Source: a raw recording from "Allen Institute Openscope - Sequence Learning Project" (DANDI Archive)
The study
Head-fixed mice on a running wheel passively watch three 2 s natural movie clips (A, B, C; greyscale footage of mice and their surroundings) while two-photon microscopy images four visual cortical areas at two depths each, before, during and after training on the fixed order A-B-C. It asks whether cortical neurons come to predict a learned sequence, and whether this is common to several areas.

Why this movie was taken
It is one recording of many, not chosen for its content: repeats 9-19 of 500, 1 min into a session with no earlier training on record. Awake female mouse 703102 (134 days; Cux2-CreERT2;Camk2a-tTA;Ai93); posteromedial visual cortex (PM), 183 µm deep. GCaMP6f in upper-layer excitatory neurons brightens when a cell fires. Left: fluorescence. Right: same field as dF/F against each pixel's median in this clip, 0% black to +71% white; a steadily bright cell is therefore dark there. Flickering speckle is noise. Pixels 1.19 µm; 142 frames over 59.32 s (about 0.42 s each, 4 raw frames averaged), smoothed, motion-corrected by the authors. Clips run back to back: A starts at 2.8 s and about every 6 s after, B 2 s and C 4 s later; no grey screen. Mean running speed per 3 s is 15-32 cm/s, lowest at 24-27 s.

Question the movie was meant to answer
Which cells brighten, when, and does their activity bear any relation to the clips or to running?

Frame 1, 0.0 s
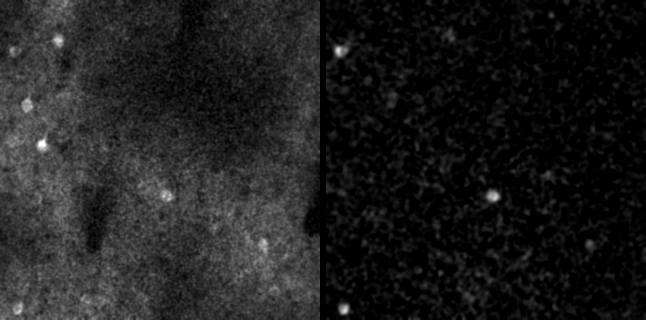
These are layer 2/3 excitatory neurons of area PM, a higher visual area that receives input from primary visual cortex and from other cortical and thalamic sources. In an awake mouse, visual drive, recurrent input and running-related state all shape when such cells spike. Each spike admits calcium through voltage-gated channels, and GCaMP6f brightens within about a tenth of a second, then fades over several tenths or longer, so a glowing soma reports recent firing, most visibly bursts. Unlabelled blood vessels probably make the dark gaps, and a vessel nearer the surface may shade the broad dim zone.

The experiment asks whether repeated A-B-C makes cells anticipate what comes next. With so few repeats, this clip mainly gives a baseline of clip-driven and running-related activity.

The population is now sparsely active, about 1.2 s into clip B. Three somata stand well above their own medians: one near the centre, one at the upper-left edge and one in the lower-left corner, with a fainter one to the lower right. Three other cells on the left are bright in fluorescence yet dark in dF/F, so they are near their usual level, through high expression, resting calcium or sustained firing. One frame cannot link any cell to B or to running.

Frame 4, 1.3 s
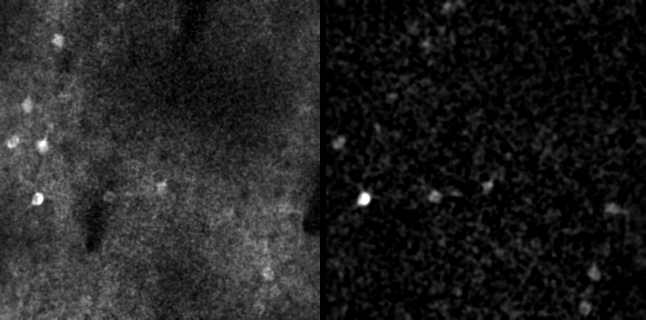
The active set turns over almost completely within 1.3 s, with brief bursts passing from one small group of cells to another. The central and upper-left cells fade within one to two frames and the lower-left cell slightly later, as expected when firing stops and calcium is pumped out of the cytosol.

Meanwhile a left-edge cell lights up at 0.4 s, first as a ring because GCaMP6f is largely kept out of the nucleus, peaks at 0.8 s and is mostly gone by 1.3 s. A lower-central cell flashes and fades over the same period. The left-edge cell began rising during late B, so the switch to C at 0.8 s did not start it.

About 0.5 s into C, a different left-hand cell fires strongly and several others weakly, including one beside the vessel and probably a neighbour of the earlier central cell. C's onset or early content may drive them, but only later repeats can separate that from spontaneous firing.

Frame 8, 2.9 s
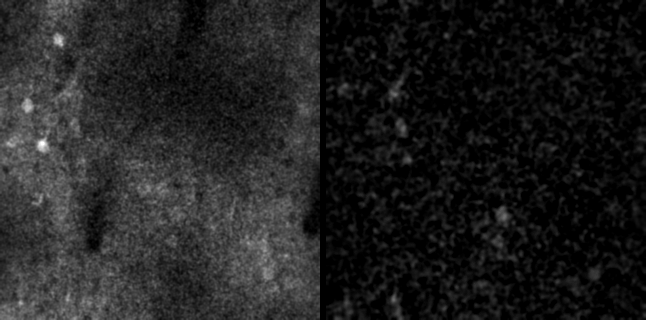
A second group of PM neurons fires during the later part of clip C as the early-C group falls silent. The strong left-hand cell drops to a dim ring at 1.7 s and is nearly gone by 2.1 s, consistent with a short burst followed by calcium clearance. A cell below the centre rises from faint at 1.7 s to a peak at 2.5 s, and another in the upper left appears at 2.1 s and strengthens, so both probably keep spiking over several frames. The near-central and right-edge cells active early in C brighten again at 2.5 s. These staggered times could reflect different content within C, but one pass cannot exclude spontaneous firing.

By 2.9 s almost all of this signal is gone. The steadily bright cells keep their place and outline, so the loss most simply means that the late-C bursts have ended and calcium has been cleared, although a small change in depth cannot be ruled out. Clip A has run only about 0.1 s, so its content is unlikely to have silenced them. A faint lower-left soma is just emerging as the clips change, too weak to read alone.

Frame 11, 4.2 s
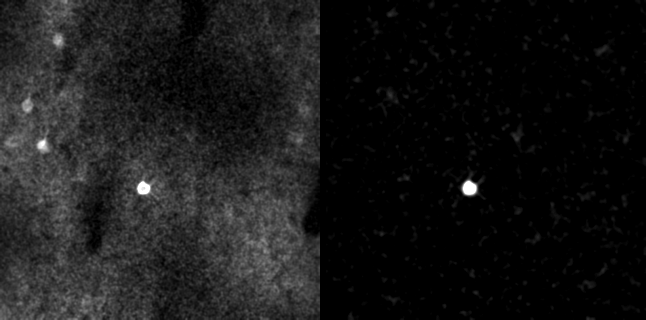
Firing in PM during clip A passes from a scattered group of cells to one intense burst. About 0.6 s into A, four somata rise together: one in the upper left, one at the right edge and two neighbours in the lower left. Within one frame they drop to faint remnants, and by 4.2 s they are almost gone, as brief bursts would leave them.

A cell just right of the vessel, a dim ring at 3.4 and 3.8 s, then jumps past the dF/F ceiling within about 0.4 s, 1.4 s into A. Its proximal dendrites light up with it, probably because back-propagating spikes open calcium channels there. This suggests a strong spike burst, of unknown spike count. Its neighbours stay quiet, so a field-wide running or arousal signal is an unlikely sole cause. A preferred feature in A or spontaneous firing fits better; the next A, near 8.8 s, offers a first test.

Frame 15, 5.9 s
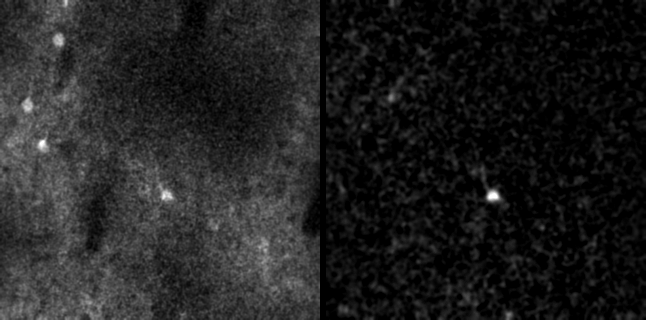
The burst cell beside the vessel stops firing and clears its calcium as clip A gives way to B at 4.8 s. Its dendrites drop out of view by 4.6 s while the soma is still a bright ring, perhaps because thin processes extrude calcium faster, or simply because their signal was weaker. The soma is faint at 5.0 s and gone by 5.5 s.

A cell at the upper-left edge begins rising by 4.6 s, before B starts, and peaks at 5.0 s, so B's onset did not trigger it. A weak lower-left corner signal follows at 5.5 s.

At 5.9 s, 1.1 s into B, a different neuron near the centre fires abruptly, its soma and one ascending process brightening together. By position it may be the central cell seen at 0.0 s, 1.2 s into the previous B. If so, this is a first hint of reliable tuning to B's content, but two coincident bursts could be chance; B near 12 s should test it.

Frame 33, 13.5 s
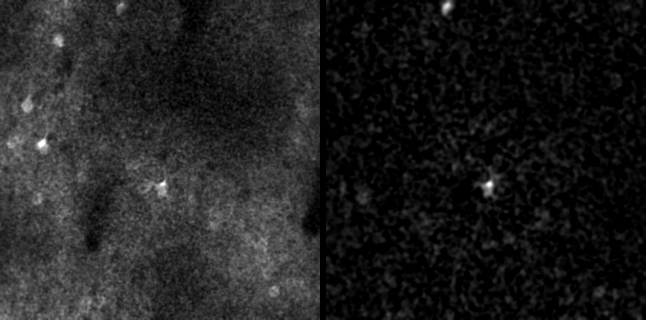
The first repeats of all three clips suggest that many PM neurons fire at preferred moments of the movies. In A, the group of 3.4 s returns at 9.3 s, 0.5 s into the clip: the right-edge cell at +63% dF/F, both lower-left neighbours and, weakly, the upper-left cell. The vessel-side cell then bursts again at 10.1-10.5 s, 1.3-1.7 s into A, as it did at 4.2 s but at about +53%, below the dF/F ceiling. Same timing with a smaller calcium rise implies fewer spikes, while the running speed hardly changed.

In B, the central cell of 0.0 and 5.9 s lights up at 12.2 s, 1.4 s into the clip, at +38% against +65% before, so it has fired in three successive Bs. The upper-left-edge cell of 0.0 s returns with it, though it missed the B between.

The bright cell now, 0.7 s into C, is an adjacent one about 12 µm from the central cell. It also fired twice in each of the previous two Cs. The left-hand early-C cell fires at 7.2 s, 0.3 s into C, and weakly now. Input matched to each clip's content explains this best; two or three passes still leave room for chance.

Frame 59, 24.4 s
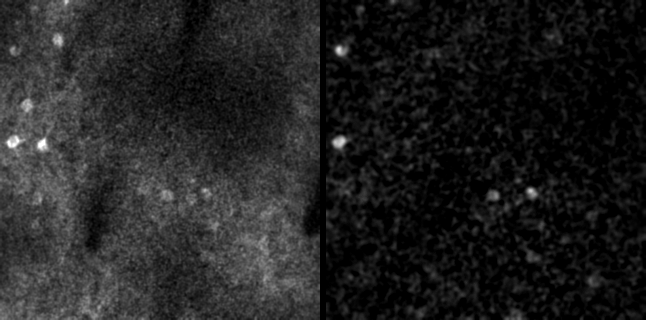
PM neurons now fire at matching moments of clip A for a third and fourth time, which makes drive by its content much likelier than chance. The right-edge cell, two lower-left neighbours and an upper-left cell rise at 15.1-15.6 s and together at 21.5 s, 0.7 s into A. The vessel-side cell then bursts past the dF/F ceiling from 16.0 s and again at 22.3 s, so it has fired in all four As. The 16 s burst stays bright for about 1.7 s, twice as long as the others, as prolonged spiking would.

From about 15 to 21 s roughly twice as many cells are active at once as before, although running stays near 28 cm/s. One cell right of centre stays bright from 17.7 to 20 s together with an ascending process, probably its apical dendrite, and follows no clip boundary. A change in cortical state may recruit extra cells, but the central B cell is weak at 18.1 s (+19%), so the gain does not rise everywhere.

The left-hand cell fires strongly at 17.7 and 23.6 s in B as well as 19.4 s in C, so it is not exclusive to C; perhaps both clips share a feature it prefers. The upper-left-edge and central cells return at 24.0 s, 1.1 s into B. Running is only starting its slowest period, so its influence remains untested.

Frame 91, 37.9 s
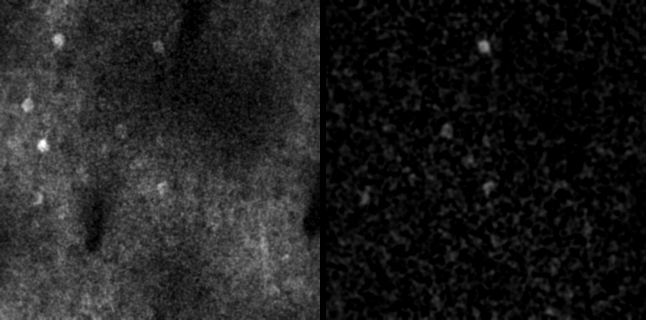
PM neurons keep firing at the same phase of clips A, B and C, including while the mouse runs slowest, so fast running is not required. During 24-27 s, at about 15 cm/s, the left-hand cell fires past the dF/F ceiling 0.4 s into C, and the near-central and upper-vessel cells follow at 25.7 and 26.1 s. The vessel-side cell bursts at 28.2 s, after a dim soma ring at 27.3 s, and again at 34.1 s, 1.3 s into A. With six bursts in six As, chance is a very unlikely explanation.

In B, the upper-left-edge cell fires at 30.3 and 36.2 s, about 1.4 s in, and a cell below and right of centre peaks beside it both times, as at 12.6 s. Now, 1.1 s into C, the upper-vessel cell lights up as it did at 26.1 and 32.0 s, with the near-central cell faint. The strong response at 32.0 s of a cell on the right edge, near the vessel there, does not recur.

Responses vary in size: the central B cell is clear at 29.9 s but absent in the B of 36 s, while its B-tuned neighbours fire strongly. Cell-specific input or adaptation could gate it better than a shared state change. Because the clip order never changes, prediction cannot be separated from direct visual drive here.

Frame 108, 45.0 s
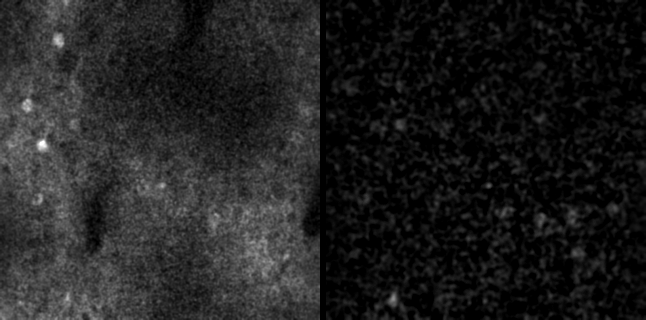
PM neurons replay much of the same firing order through another A-B-C pass, further strengthening the case for drive by clip content. The A group fires again at 39.1-39.5 s, the right-edge cell near the dF/F ceiling but one of the two lower-left neighbours weakly. The vessel-side cell bursts past the ceiling at 40.4 s, 1.5 s into A, its proximal dendrites bright again. This is its seventh burst in seven As, and it has faded to a dim soma by 41.2 s. At 42.1 s, 1.2 s into B, the upper-left-edge cell returns, and so does the central B cell (+47%) that was missing one pass earlier.

About 1.0 s into C, at 43.8 s, the near-central cell fires much more strongly than at 37.9 s, while the cell near the upper vessel responds more weakly. Opposite changes suggest cell-specific variability rather than a shared gain change from running or arousal alone.

Now, 0.2 s into A, one lower-left cell brightens as it did at 39.1 s, 0.3 s into A. Starting within a few tenths of a second of A, it probably responds to A's opening, though anticipation cannot be excluded. A faint lower-right cell was active at this clip change before, from 38.7 s, and so began in late C.

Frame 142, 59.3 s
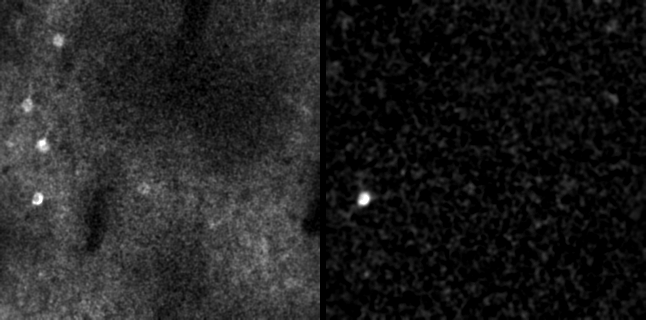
PM neurons repeat much of their clip-locked firing order over two and a half more passes. The vessel-side cell bursts at 46.3, 52.2 and 58.5 s, 1.3-1.6 s into A each time, and has now fired in all ten As. The A group fires strongly at 45.4 and 51.3 s but weakly at 57.2 s, when its right-edge cell reaches only +22% against about +70% before. The following vessel-side burst is full-sized, so the two vary separately within one clip.

The left-hand cell fires strongly in B at 47.5 s, with its dendrites lit, at 53.4 s and again now, 0.4 s into B. It also fires 0.2-0.3 s into C at 49.2 and 55.1 s, about +54% and +43%, yet stays near baseline in A. "Early-C cell" is therefore too narrow a label: a feature shared by B and C fits better than a response to every scene change.

The central B cell is strong at 48.0 s, and the upper-left-edge cell returns at 48.4 and 54.3 s. At 54.7 s a left-edge cell, the late-B cell of 0.4 s, nears the dF/F ceiling. In C, the near-central cell is weak or moderate, and the right-edge cell of 32.0 s fires again at 56.0 s, at the same phase. Such recurrence favours visual drive over running alone, but the fixed clip order leaves prediction untested.

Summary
Layer 2/3 excitatory neurons in PM receive visual input, recurrent input and signals related to running. They fire in brief bursts that GCaMP6f reports as somatic calcium rises, mostly cleared within one or two seconds. Activity stayed sparse, passing in a repeated order from one small group of cells to another as clips A, B and C cycled.

Most active sites were clip-locked: 58 of the 80 brightest (a few are processes or share a cell) repeated their timing better than chance. In A, a right-edge cell and one lower-left cell fired 0.3-0.7 s in, in all ten presentations, with another lower-left cell and an upper-left cell in most. The vessel-side cell followed at 1.3-1.7 s, also ten of ten. In B, the central and upper-left-edge cells fired 1.0-1.5 s in, in most Bs. In C, a near-central cell fired in all ten, and an upper-vessel cell about 1 s in, in most. A minority followed no clip, such as the cell bright from 17.7 to 20 s.

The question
Largely answered for the clips: which cells brighten and when is set mainly by the phase of the clip, while response size varies from repeat to repeat. The central B cell, for example, was absent near 36 s and near its strongest at 48 s.

For running, the movie gives less, because the mouse never stopped. Cells kept their timing through the slowest period (24-27 s), so fast running is not required. More cells tended to be active when running was slower (r = -0.50 over twenty 3 s bins), matching the average negative link between running speed and activity reported for PM [PMC8967903]. One minute is too short to trust it, and the busiest period (15-21 s) came at a steady 28 cm/s.

Clip order never changed here, so this movie cannot test prediction. Two later recordings of the same field help. With the mouse stationary, the near-central cell still fired in C and a cell at the vessel-side position usually in A. With random order, after training, the near-central cell fired in seven of nine Cs, after A, B, C or grey alike, and not during grey. That favours visual drive for this cell.

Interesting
First, the vessel-side cell keeps its timing but not its strength: bursts at 10.5 and 52.2 s were weakest, and the 16 s one longest. A weak ring precedes some bursts (3.8, 21.5, 27.3, 45.4 s). An earlier scene feature may depolarise it before the preferred one arrives. The 16 s burst fell in the period when extra cells were recruited, so cortical state may set gain, but the central B cell was weak then, so no uniform gain explains it. V1 cells likewise keep their moments in a movie while their gain varies across weeks [PMC8397750]. Unsaturated traces regressed on running, pupil and eye position would test it.

Second, the left-hand cell fires in the first second of C in most repeats and of B in about half, with little in A. A detector of abrupt scene changes should also fire at A, so a feature shared by B and C is likelier. I am confident in the pattern, less in the cause. Shuffled clip order and inserted grey screens would separate these.

Third, three nearby cells prefer different clips: the vessel-side cell A, the central cell B about 29 µm away, and its neighbour C only 12 µm further. Each kept its position and preference across repeats, so confusion between them is unlikely. This suggests finely intermixed tuning, as in V1, where similar tuning is only weakly clustered [PMC4974656]. Segmented traces with neuropil correction over all 500 repeats would show how general it is.

